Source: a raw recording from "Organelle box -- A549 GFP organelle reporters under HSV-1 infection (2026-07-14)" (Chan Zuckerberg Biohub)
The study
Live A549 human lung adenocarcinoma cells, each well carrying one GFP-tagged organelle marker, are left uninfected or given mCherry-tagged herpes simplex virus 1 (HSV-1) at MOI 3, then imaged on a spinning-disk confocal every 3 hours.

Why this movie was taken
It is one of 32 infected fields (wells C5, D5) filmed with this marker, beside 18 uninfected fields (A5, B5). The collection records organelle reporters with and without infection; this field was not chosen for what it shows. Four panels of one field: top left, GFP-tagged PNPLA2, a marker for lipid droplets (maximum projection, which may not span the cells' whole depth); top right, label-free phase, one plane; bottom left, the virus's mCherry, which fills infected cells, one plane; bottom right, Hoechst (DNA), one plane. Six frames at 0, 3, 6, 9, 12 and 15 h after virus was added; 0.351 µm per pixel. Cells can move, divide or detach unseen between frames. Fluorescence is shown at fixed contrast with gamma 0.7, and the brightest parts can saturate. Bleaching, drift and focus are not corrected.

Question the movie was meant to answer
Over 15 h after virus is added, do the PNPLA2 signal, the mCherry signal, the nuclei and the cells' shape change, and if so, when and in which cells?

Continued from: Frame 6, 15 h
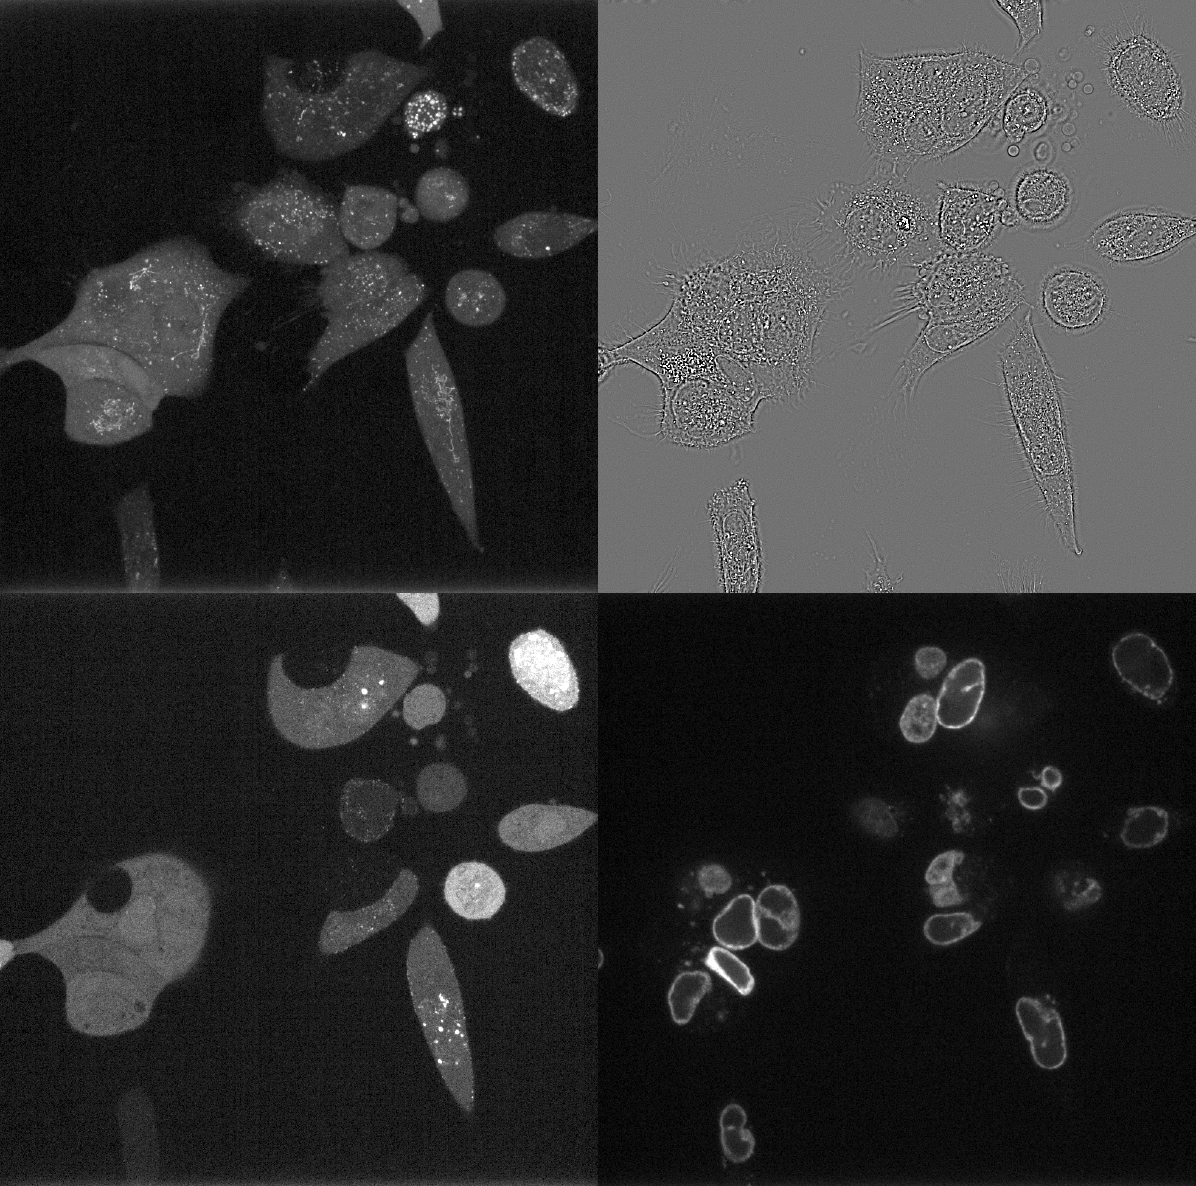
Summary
HSV-1 uses the A549 nucleus to express genes and copy DNA, while PNPLA2 starts fat release at lipid droplets. At 0 h all cells lacked mCherry, with PNPLA2 on puncta over a diffuse pool. One isolated cell clearly expressed viral mCherry by 3 h and several by 6 h. By 9 h the round cells and two upper-cluster cells were positive, one of them barely, and the left group followed faintly by 12 h, brightening by 15 h. Cells contracted earlier than most showed mCherry: the area they cover fell about 18% by 3 h and by half by 12 h. Some rounded before detectable mCherry, one retracted by 9 h but re-extended by 15 h, and another probably collapsed and blebbed. Textured nuclei became hollow with DNA at the rim, probably as replication compartments expanded; in some isolated cells this began before clear mCherry, in the upper cluster at about the same time. PNPLA2 puncta persisted in many infected cells, while strands or tangles came and went from 6 h. The puncta-bearing flat central cell stayed without clear mCherry.

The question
MCherry clearly changes: it is absent at 0 h, clear in one cell at 3 h, and in most at 12–15 h, with staggered onset and unequal brightness. Nuclei hollow from 3–6 h in isolated cells, 9–12 h in the upper cluster and 12–15 h in the left group; nuclei in three uninfected fields stay filled, so focus alone does not explain this. Shape changes too: covered area halves here and falls by about half in two other infected fields, while uninfected fields gain area, so contraction goes with infection even though it precedes mCherry in many cells. PNPLA2 puncta per cell area fall by about 40%, but fall by about 60% in uninfected fields, so that loss cannot be assigned to infection. Bold PNPLA2 strands appear at 6, 9, 12 and 15 h in individual cells; similar ones occur in the two other infected fields, whereas the three uninfected fields show mainly fine perinuclear signal.

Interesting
First, infected cells may fuse. In the upper cluster at 12 h, a textured nucleus lay in a region with dim PNPLA2 and almost no mCherry; at 15 h it apparently shares an evenly labelled outline with a hollow nucleus. The left group looks similar, while the lower central pair keeps a sharp border. Confidence is moderate, because overlap or movement could mimic mixing. Mixed cells carrying different cytosolic dyes, a membrane marker and faster imaging would test it, as would virus lacking glycoprotein B.

Second, PNPLA2 strands come and go, often within a few hours of mCherry onset, and seem tied to infection. They could be lipase on remodelled membrane or protein assemblies. Their presence is clear, their cause uncertain. Co-staining for neutral lipid, ER, mitochondria and microtubules, with endogenous PNPLA2, would help.

Third, compact nuclei sit in mCherry-free pockets at 15 h, perhaps in uninfected cells wrapped by infected neighbours, or dying cells. Confidence in the exclusion is high, in its cause low. Z-stacks with viral ICP4 and caspase staining would separate these.

